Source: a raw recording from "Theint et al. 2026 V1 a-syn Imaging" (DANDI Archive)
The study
Lewy body dementias involve alpha-synuclein aggregates in cortical neurons and impaired visual perception. Thy1-jRGECO1a mice received alpha-synuclein pre-formed fibrils, which seed aggregates, or a control solution in primary visual cortex (V1), and were imaged awake through a cranial window over the following months.

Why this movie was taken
It is one of many recordings made to measure spontaneous and visually evoked activity. It shows upper-layer V1 of awake, head-fixed mouse 969, 4 months after injection; which injection is not stated, nor is the depth. Left: two-photon fluorescence of jRGECO1a, a red calcium indicator that brightens when neurons and their processes fire; it does not report aggregates. Right: same field, dF/F above each pixel's 30th percentile, 0% black to +60% white; faint flickering grain is photon noise. By protocol, gratings in one of 8 directions were shown to the opposite eye for 1 s, with 3 s of gray between; onsets and directions are not in the file. The clip is a 60 s excerpt (raw frames 301-900 of 1500, 10 Hz), four averaged per frame (0.4 s), so fast events are blurred. Pixels 1.1 µm. Frames are rigidly aligned and smoothed; motion in depth and bleaching are uncorrected.

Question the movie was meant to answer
What activity, if any, do V1 neurons and processes show during grating presentation, where and when?

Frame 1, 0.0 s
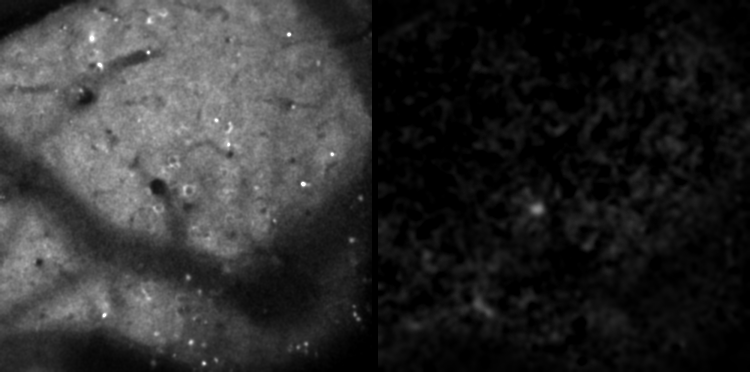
This is a patch of upper-layer V1 in an awake mouse, where excitatory neurons expressing jRGECO1a under Thy1 sit within a dense felt of dendrites and axons, the neuropil. Spikes open voltage-gated calcium channels, and the sensor brightens as calcium enters; synaptic input can add calcium in dendrites. Somata appear as small rings because the sensor is largely excluded from the nucleus. Broad dark bands are large vessels, probably at the pial surface and shadowing the tissue beneath, while the small dark discs and streaks are vessels within it. Steady bright puncta are probably sensor accumulated in lysosomes, known for jRGECO1a, or lipofuscin, so their brightness does not mean firing.

In normal mouse V1, neurons tuned to orientation and direction are intermingled, so a grating should recruit a scattered subset, with shared input also raising neuropil calcium. The recording tests what responses occur here, four months after fibrils or control.

At this moment the network is mostly quiet. One compact, soma-sized spot is clearly above baseline, coinciding with a ring-shaped cell beside a penetrating vessel, so that neuron has probably just fired. A weaker elongated signal lies across the large vessel. The neuropil stays near baseline, with no sign of a population response; a single frame cannot link either signal to a grating.

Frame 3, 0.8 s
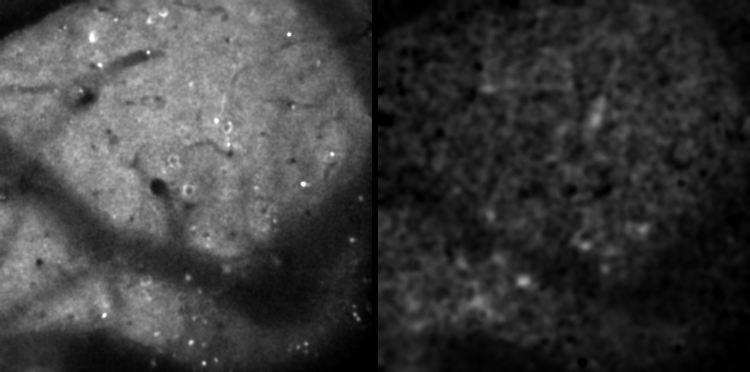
Between 0.4 and 0.8 s the tissue goes from near quiet to a weak, widespread rise in jRGECO1a signal. Neuropil calcium lifts by about 6% across most of the field, slightly more in the patch beyond the large vessel, where a few compact spots stand out. In the main patch, an elongated process brightens above the paired ring-shaped cells, with a fainter thin extension. It is probably a dendrite carrying calcium from backpropagating spikes or synaptic input. Shared input, from a grating or a change in arousal, could raise many processes together like this.

Tissue movement in depth is an alternative: the ring by the penetrating vessel is no longer distinct, and some spots darken as others brighten. The process also newly appears in fluorescence, but dF/F is computed from that same fluorescence, so this fits calcium entry as well as a focus change.

That neuron's signal had already weakened at 0.4 s, compatible with calcium clearance after firing, though loss of focus may contribute.

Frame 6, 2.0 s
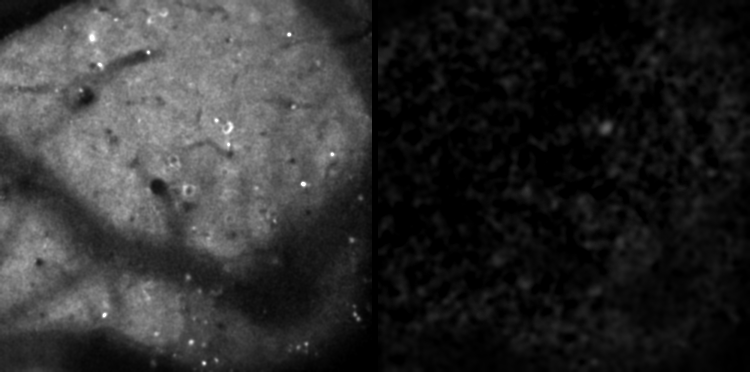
The shared rise is ending: neuropil calcium eases from about 9% at 0.8 s through 6% and 5% at 1.2 and 1.6 s, then falls to near baseline by 2.0 s, including in the patch beyond the large vessel. Fading shared input with calcium clearance explains this, because in other Thy1-jRGECO1a mice the signal halved within about 110-180 ms after grating responses [PMC6181368]. A small return of the tissue in depth is possible but not needed.

One neuron stands out. In the ring-shaped pair, the larger cell begins to brighten at 1.2 s, is strongest at 1.6 s and is nearly the only signal left at 2.0 s, with its ring brighter in fluorescence too. It probably fired, and with so fast a sensor its signal suggests firing that outlasted the shared input. The neighbouring process faded as this soma rose. Backpropagation takes milliseconds and would run from soma to dendrite, so this order suggests separate cells. A compact spot beside the large vessel persisted from 0.8 to 1.6 s, then faded. A response to a grating remains possible but untested.

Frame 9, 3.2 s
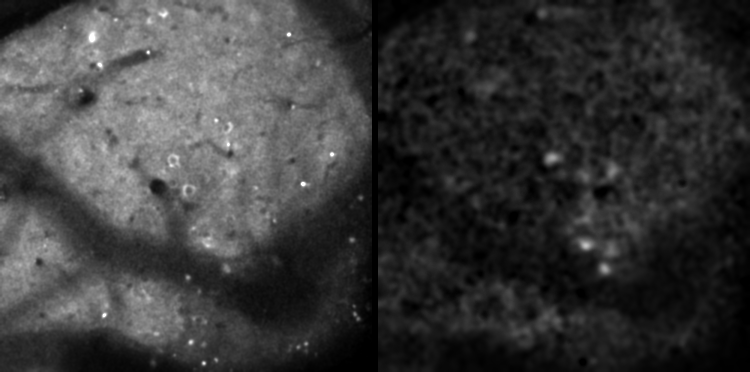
Activity passes to a different neuron as the calcium of the cell in the ring-shaped pair clears: that cell's signal is largely gone by 2.4 s, and its ring dims. At the same time a ring-shaped neuron near the penetrating vessel brightens and stays raised through 3.2 s, its cytoplasmic ring clearer in fluorescence. It probably fired, and since the sensor decays within a few hundred milliseconds it probably kept firing. A second compact spot next to that vessel lasts only one frame.

From 2.4 s neuropil calcium climbs steadily, reaching about 8% by 3.2 s, when compact spots stand out near the large vessel. Shared input or arousal could do this. An elongated signal at the main patch's margin at 2.8 s is replaced by separate spots at 3.2 s, either because different cells and processes take up calcium in turn or because the tissue moves in depth. This rise builds about 2.4 s after the first. Gratings start 4 s apart, so the two are unlikely both to be simple onset responses.

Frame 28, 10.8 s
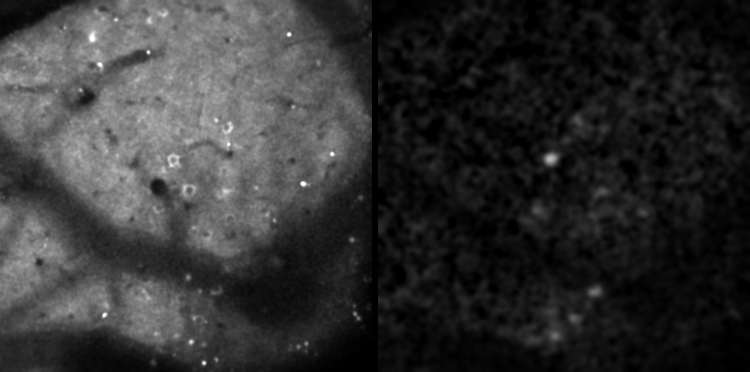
Individual cells and processes act in turn, and one neuron fires strongly with a broad neuropil peak at 7.6 s. The neuropil rise that was building at 3.2 s reaches about 10% at 3.6 s, and a second peak of about 11% comes 4 s later, as gratings do, though two peaks cannot establish visual locking. Between them, at 5.6 s, the larger cell of the ring-shaped pair brightens beside the thin process seen at 0.8 s.

At 7.2 s a long, branching process, probably a dendrite, lights up toward the large vessel, ending at a compact spot. By 7.6 s an elongated soma beside its lower part exceeds the 60% display limit. This soma stays at one site, bright at 8.0 s and again at 9.2-10.0 s after a dip, and is nearly lost by 10.8 s. Signal lasting over 2 s in a sensor that halves within about 110-180 ms [PMC6181368] suggests repeated or sustained firing. Whether the long process belongs to this neuron is uncertain. The ring-shaped neuron near the penetrating vessel, active at 3.2 s, is bright again at 10.8 s, which suggests renewed firing.

The spot beside the large vessel peaks with the neuropil at 3.6 and 7.6 s, but it was also bright at 0.8-1.6 s.

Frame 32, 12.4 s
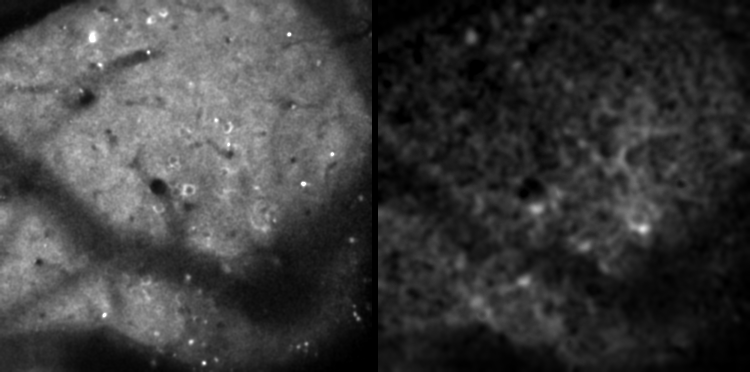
The network goes from brief, separate cell signals, through near silence, to a strong shared neuropil rise. The ring-shaped neuron bright at 10.8 s is almost back to baseline by 11.2 s, when a second ring-shaped neuron close to the penetrating vessel rises along with the larger cell of the ring-shaped pair. Both probably fired briefly. By 11.6 s almost nothing is above baseline.

Neuropil calcium then lifts at 12.0 s and climbs to about 13% above this low by 12.4 s, most in the main patch near the large vessel, where branching processes and a bright spot stand out. A spot beside the penetrating vessel marks the cell that was active at 0.0 s, so it has probably fired again. Shared synaptic input or arousal could drive the neuropil. Curved, partly ring-like structures appear in fluorescence, as either calcium entry or a depth shift would produce. The penetrating vessel looks dark beside them only by contrast, since its lumen does not dim. The rise begins about three grating cycles after the first, but the peaks at 3.6 and 7.6 s fall at another point of the cycle, so visual locking remains unproven.

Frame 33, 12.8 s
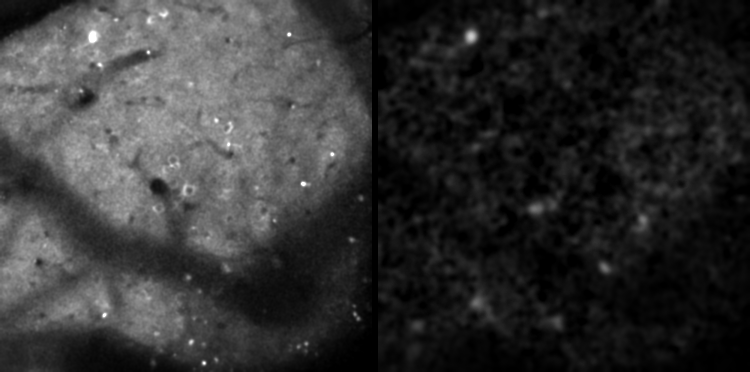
Shared neuropil activity drops quickly but does not end: calcium falls from about 9% to 4% in one 0.4 s step, still well above the low at 11.6 s. In other Thy1-jRGECO1a mice the sensor signal halved within about 110-180 ms [PMC6181368], so a brief shared input followed by calcium clearance is enough to explain the fall, and with so fast a sensor the remaining signal implies continuing input. The branching processes fade from dF/F and fluorescence together, as clearing calcium would make them do, although a change in depth cannot be excluded.

The ring-shaped cell beside the penetrating vessel, at the site active at 0.0 s, stays raised in the same place, so it is probably still firing or has only just stopped. A compact spot at the large vessel's edge sharpens as others fade, and the distant steady punctum brightens again, as at 7.2 s. Since lysosomal or lipofuscin signal should not follow spikes, this pairing favours a small focus change there over a grating response.

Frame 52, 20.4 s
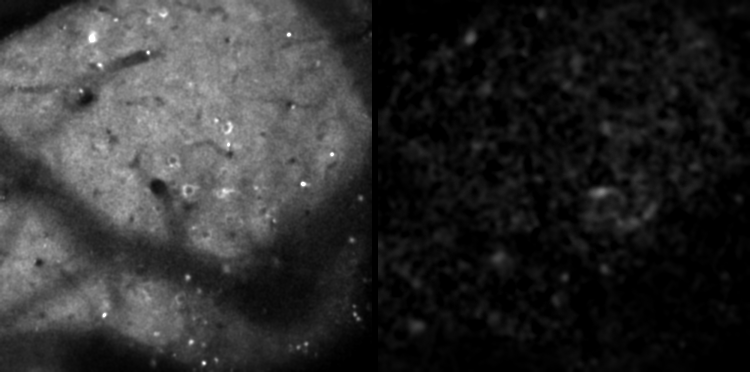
Two neighbouring neurons fire while shared activity is low, and the neuropil then rises twice. At 15.2 s the ring-shaped neuron near the penetrating vessel that rose at 11.2 s brightens with a branched neuron beside it, while the surrounding neuropil sits below its usual level. The branched cell is the neuron that fired at 7.6-10.0 s. Thin branches converging on it look like dendrites carrying calcium. Because both stand out against low neuropil, firing is likely. Both have largely gone by 16.8 s, as expected if their calcium is cleared.

From 17.2 to 18.4 s neuropil calcium stays raised, peaking near 9%. A ring-shaped cell just below the branched neuron brightens at 17.2 s, and the branched neuron itself is bright again at 17.6 s, so local firing probably accompanies this shared input or arousal. All subside by 19.2 s. A second, briefer rise at 20.0 s includes the larger cell of the ring-shaped pair. At 20.4 s the branched neuron is modestly bright, with a faint arc beside it.

Neuropil lows at 11.6, 15.6-16.0 and 19.2 s lie close to 4 s apart. That fits the grating cycle, but stimulus times are needed to confirm it.

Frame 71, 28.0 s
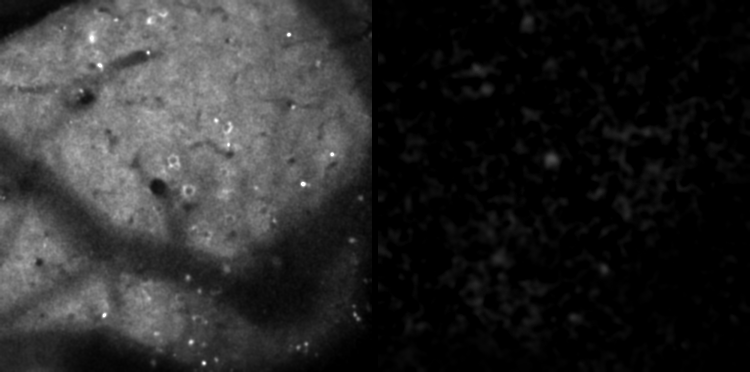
Firing passes from the branched neuron to a ring-shaped neuron near the penetrating vessel, while the neuropil rises and falls in a regular alternation. The branched neuron, bright at 20.4 s, weakens and then brightens again at 24.0 s with the surrounding neuropil near baseline, so renewed firing is likely. By 28.0 s it has faded from fluorescence too, as clearing calcium would make it do, although a depth change cannot be excluded. The ring-shaped neuron is brightest at 26.4 s, with the neuropil low. It is already weaker at 26.8 s, almost alone in a quiet field, and rises modestly again by 27.6-28.0 s. This is the cell active at 3.2 and 10.8 s, and it has probably fired again.

Broad but weak neuropil rises, about 4%, peak at 21.2 and 25.2 s, and deeper lows of about 8% below baseline follow at 23.2 and 27.2 s. Both pairs lie 4 s apart, as gratings would. The distant steady punctum rises and dims with the rises, so some tissue movement may share this timing. A compact spot beside the penetrating vessel joins both rises but is also bright at 24.0 s, so it gives no clean evidence of grating locking.

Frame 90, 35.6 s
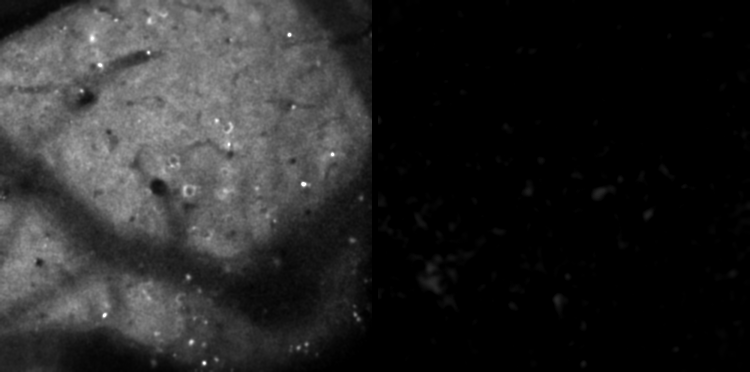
Activity stays sparse and brief, with one weak neuropil rise before shared activity falls to its lowest level so far. The ring-shaped neuron raised at 28.0 s is quiet by 29.2 s, as expected if its calcium is clearing. Compact spots beyond the large vessel light up at 30.4 s. At 32.0 s a small structure with a thin tail brightens beside that ring, at a site already active at 28.8 s, and at 34.4 s a crescent-shaped soma with a thin process brightens at the large vessel's edge. Each is probably a cell or dendrite taking up calcium as it fires. They also become visible in fluorescence then, which firing or a depth shift could produce.

Neuropil calcium lifts by only about 2-3% at 32.8-33.6 s, about two grating cycles after the 25.2 s rise. A steady bright punctum brightens with it, and another does at 34.4 s, so grating locking remains unproven.

The neuropil then sinks to about 10% below baseline at 35.2 s, two cycles after the 27.2 s low, and is still low at 35.6 s. Steady puncta as a group do not shift unusually, so this is more probably withdrawal of shared input than a field-wide change of focus.

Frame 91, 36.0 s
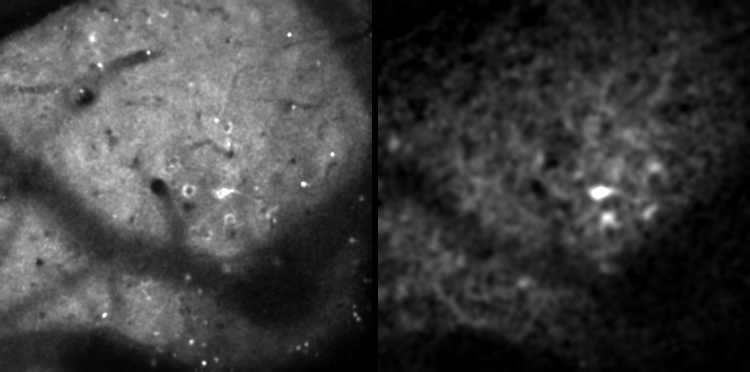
The network jumps from its deepest low to its strongest shared activity so far: within 0.4 s neuropil calcium rises by about 15% across most of the field, most near the large vessel. One neuron gives the clearest local signal. At 35.6 s this soma was a faint patch, only slightly above baseline; now it exceeds the 60% display limit and a thin process, probably a dendrite, extends from it. It is the branched neuron that fired at 7.6-10.0, 15.2 and 24.0 s. A burst of spikes, with calcium entering soma and dendrite, is likely. The ring-shaped cell next to it, bright once before at 17.2 s, brightens by about half, so it has probably fired too.

Shared synaptic input or arousal could drive the neuropil. Steady puncta do not brighten with it, and the penetrating vessel's lumen does not dim, so this is not simply a brighter image or an obvious displacement. Some rings have changed shape, so a small depth shift may alter the size of the signals. The rise comes 24 s, six grating cycles, after the one that began at 12.0 s, which would fit a shared onset delay, although not every cycle between shows such a rise.

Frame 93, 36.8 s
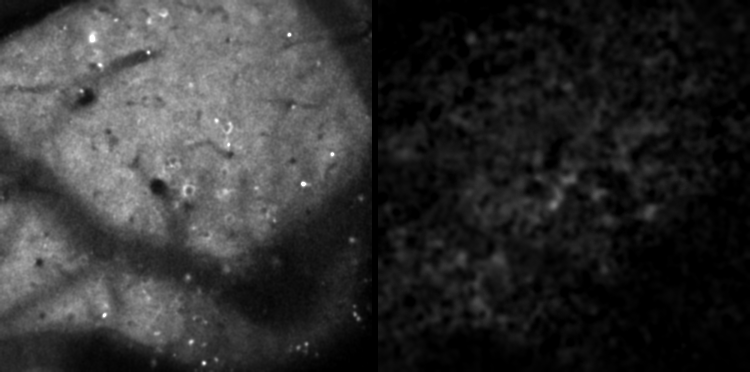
The burst of activity ends within 0.8 s, but not everywhere at once. The strongly active neuron is already weaker at 36.4 s, and its neighbouring ring-shaped cell slightly so, while neuropil calcium is still at its peak of about 12%. Meanwhile a compact cell or process nearer the large vessel, less bright at 36.0 s, reaches its maximum. Had this been only a uniform focus change, these signals should not rise and fall out of step so readily, so separate firing with calcium then being cleared is likely.

By 36.8 s the neuropil has fallen to about 4%, still above its 35.6 s low, and only faint traces remain at the active neuron and the late spot. Clearance accounts for this: in other Thy1-jRGECO1a mice the signal halved within about 110-180 ms [PMC6181368], so one 0.4 s step can remove most of a response once firing stops. The neighbouring ring and the neuron's thin process fade from fluorescence together with their calcium signal. Small spots newly visible beside the penetrating vessel leave a minor depth shift possible.

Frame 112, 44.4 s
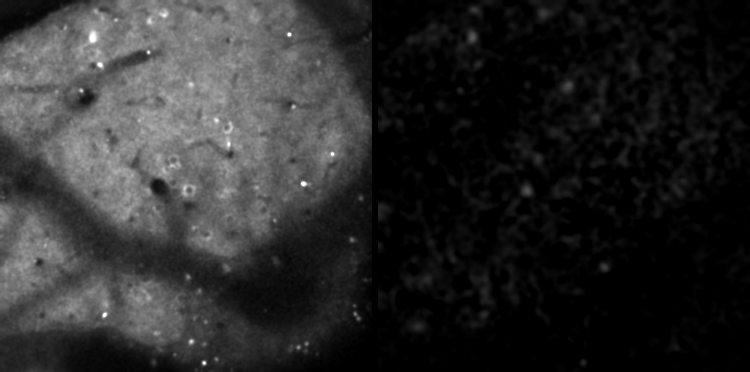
After the 36.0 s burst, activity falls back to a few separate cells and processes, with modest neuropil rises. At 38.0 s a long, thin process lights up, ending at a compact spot in the part of the main patch far from the large vessel. It is probably a dendrite or axon carrying calcium. It fades at 38.4 s while the spot is brightest and still faintly raised at 39.2 s, which could reflect slower clearance in a thicker compartment. A brief depth shift exposing the process remains possible.

The neuron that burst at 36.0 s brightens again at 39.2 s, although the neuropil is below its usual level. It dips at 39.6-40.0 s and is raised once more at 40.8 s as neuropil calcium partly returns, then is lost by 42.0 s. Its rise against low neuropil makes renewed firing plausible.

At 44.4 s two rings near the penetrating vessel are clear in fluorescence but not in dF/F, so those neurons are probably quiet rather than merely out of focus. A spot at the large vessel's edge, seen at 40.8 s, is back, but this repeat cannot establish grating locking.

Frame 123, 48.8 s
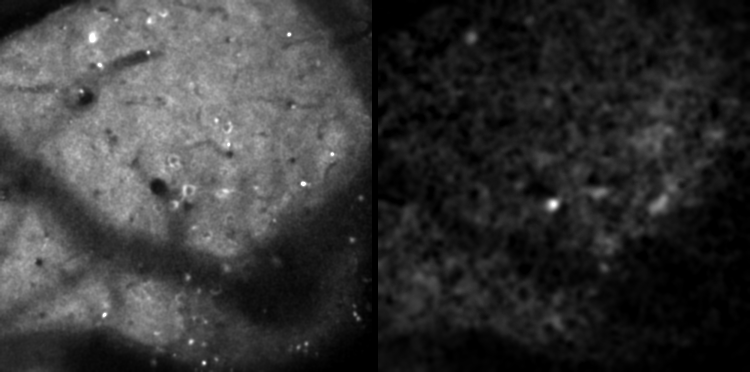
A neuron beside the penetrating vessel gives this interval's clearest evidence of firing. At 46.0 s a different ring-shaped neuron and two smaller structures brighten modestly. By 47.2 s the neuron next to the vessel exceeds the 60% limit, with thin processes radiating around it while much of the neuropil is at or below baseline. Its ring was already in focus at 44.4 s and brightens in place, which depth motion alone explains poorly. A spike burst, with calcium entering soma and dendrites, is likely, although some processes may belong to other cells. A nearby ring and a patch beyond the large vessel rise too, suggesting partly shared input.

By 48.0 s the soma is only faintly raised, compatible with calcium clearance, while the nearby ring has faded less.

At 48.8 s neuropil calcium rises broadly, with elongated structures and a compact spot beside the penetrating vessel. That spot also newly appears in fluorescence, so depth motion may contribute. Grating locking remains untested.

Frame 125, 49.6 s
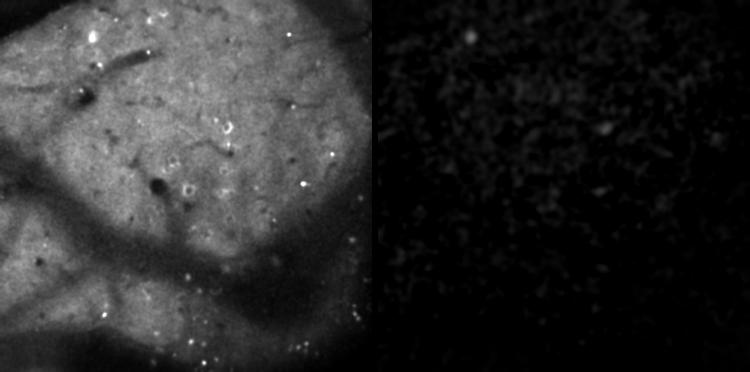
The shared neuropil signal fades over 0.8 s, leaving V1 nearly quiet. It is only partly reduced at 49.2 s, about 5%, then drops to near baseline by 49.6 s, with slight signal surviving mainly in the part of the main patch far from the large vessel. Waning input with calcium clearance fits both steps, because in other Thy1-jRGECO1a mice the sensor signal halved within about 110-180 ms [PMC6181368]. The compact spot beside the penetrating vessel fades over the same frames, as clearing calcium would make it do, while the ring-shaped neuron next to it looks cleaner, so a small depth change may add to this.

The larger cell of the ring-shaped pair behaves differently: it rises at 49.2 s as most signals fall, and stays slightly raised at 49.6 s. Weak firing is plausible, although its ring also sharpens.

The distant steady punctum keeps its modest signal while the neuropil collapses, so the collapse is not a general dimming of the image. One decline cannot be tied to a grating ending.

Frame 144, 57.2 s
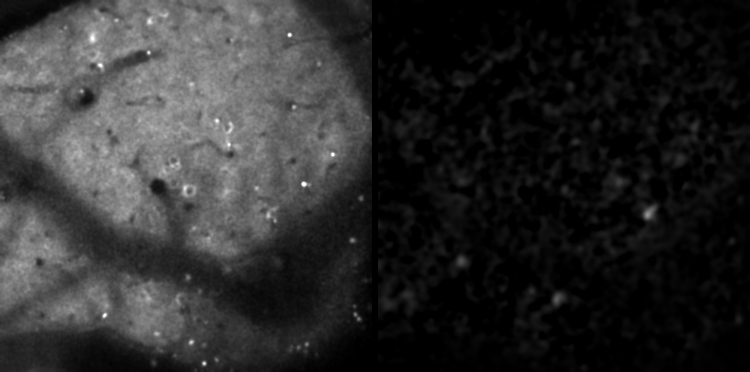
V1 passes through a brief neuropil rebound, a deep low and a modest neuropil rise, with little clear evidence of somatic firing. Neuropil calcium rebounds to about 4% at 50.0 s, then sinks to about 7% below baseline at 51.2 s, while a few compact spots are bright at 50.8 s. It lifts again unevenly from 52.8 s, first mainly in the part of the main patch far from the large vessel, to about 4% at 54.4-54.8 s, and is low once more by 55.6 s. The two lows are about one grating cycle apart. Shared synaptic input or arousal is plausible.

The strongest signal at 54.8 s is a normally steady punctum by an elongated vessel. It and a spot at the far edge of the large vessel brighten around both 50.4-50.8 and 54.4-54.8 s, and that spot has brightened at this same point in nearly every 4 s cycle of the recording. So regular a rhythm points to the stimulus cycle. Because steady puncta share it, tissue movement tied to that cycle is at least as likely as visually driven calcium.

By 57.2 s a small cluster of cells or processes near the main patch's margin brightens, along with spots beyond the large vessel. Local firing is possible, but the larger cell of the ring-shaped pair becomes less distinct, so a depth shift may contribute.

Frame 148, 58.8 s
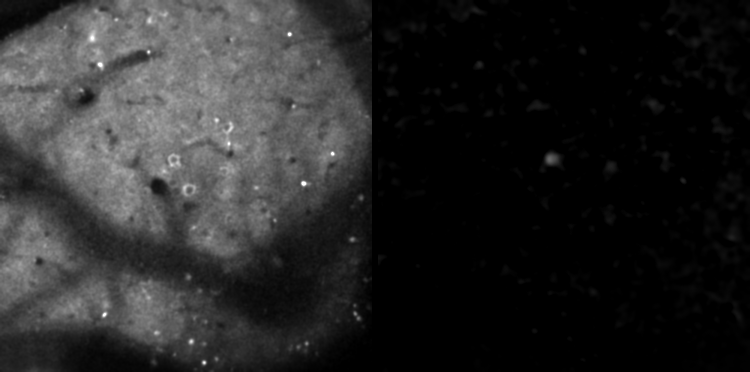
A neuron near the penetrating vessel becomes almost the only active cell as neuropil calcium falls to or below baseline. The cluster seen at 57.2 s is gone from dF/F by 57.6 s and fades from fluorescence, which either a completed, brief calcium transient or a depth shift would produce. Neuropil then lifts only weakly at 58.0 and 58.4 s.

At 58.4 s the neuron's ring is faintly raised next to a brighter compact spot, which is lost by 58.8 s. The soma then brightens while the neuropil drops, and a neighbouring ring, in focus throughout, shows no clear rise. This independence makes firing plausible, with calcium entering the cytoplasm, although the active ring also sharpens, so focus may add to it. It is the cell active at 3.2, 10.8 and 26.4 s, which fall at a similar point of the 4 s cycle.

The punctum by the elongated vessel brightens again at 58.0 s and is nearly gone at 58.8 s. This roughly continues its 50.8 and 54.8 s recurrence, so the rhythm holds there, but a normally steady punctum is more likely moving than firing.

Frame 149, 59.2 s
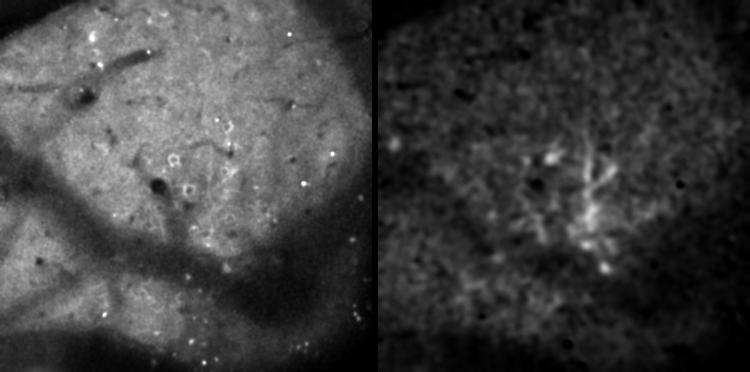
V1 goes from near silence to a broad neuropil rise of about 15% within 0.4 s, and a long, forked process lights up near the large vessel. Its trunk and branches look dendritic, probably carrying calcium from backpropagating spikes or strong synaptic input. Shared visual input or arousal could raise the surrounding neuropil.

The trunk and the spot at its lower end closely match the process that lit up at 7.2 s, so this is probably the same dendrite becoming active again. Streaks along the tree and a spot at the large vessel's edge appear in fluorescence, as calcium entry or a depth shift would produce. The penetrating vessel looks darker only against its brightened surroundings, since its lumen does not dim. The two appearances of the tree are 52 s apart, thirteen grating cycles, which would fit a visual response. However, two occurrences cannot prove it, and the tissue could also have returned to a similar depth.

The neuron near the penetrating vessel stays raised and brightens further, now with a short extension, while its ring remains in focus and the neighbouring ring shows little rise. This strengthens the case that it fired at 58.8 s and is still firing.

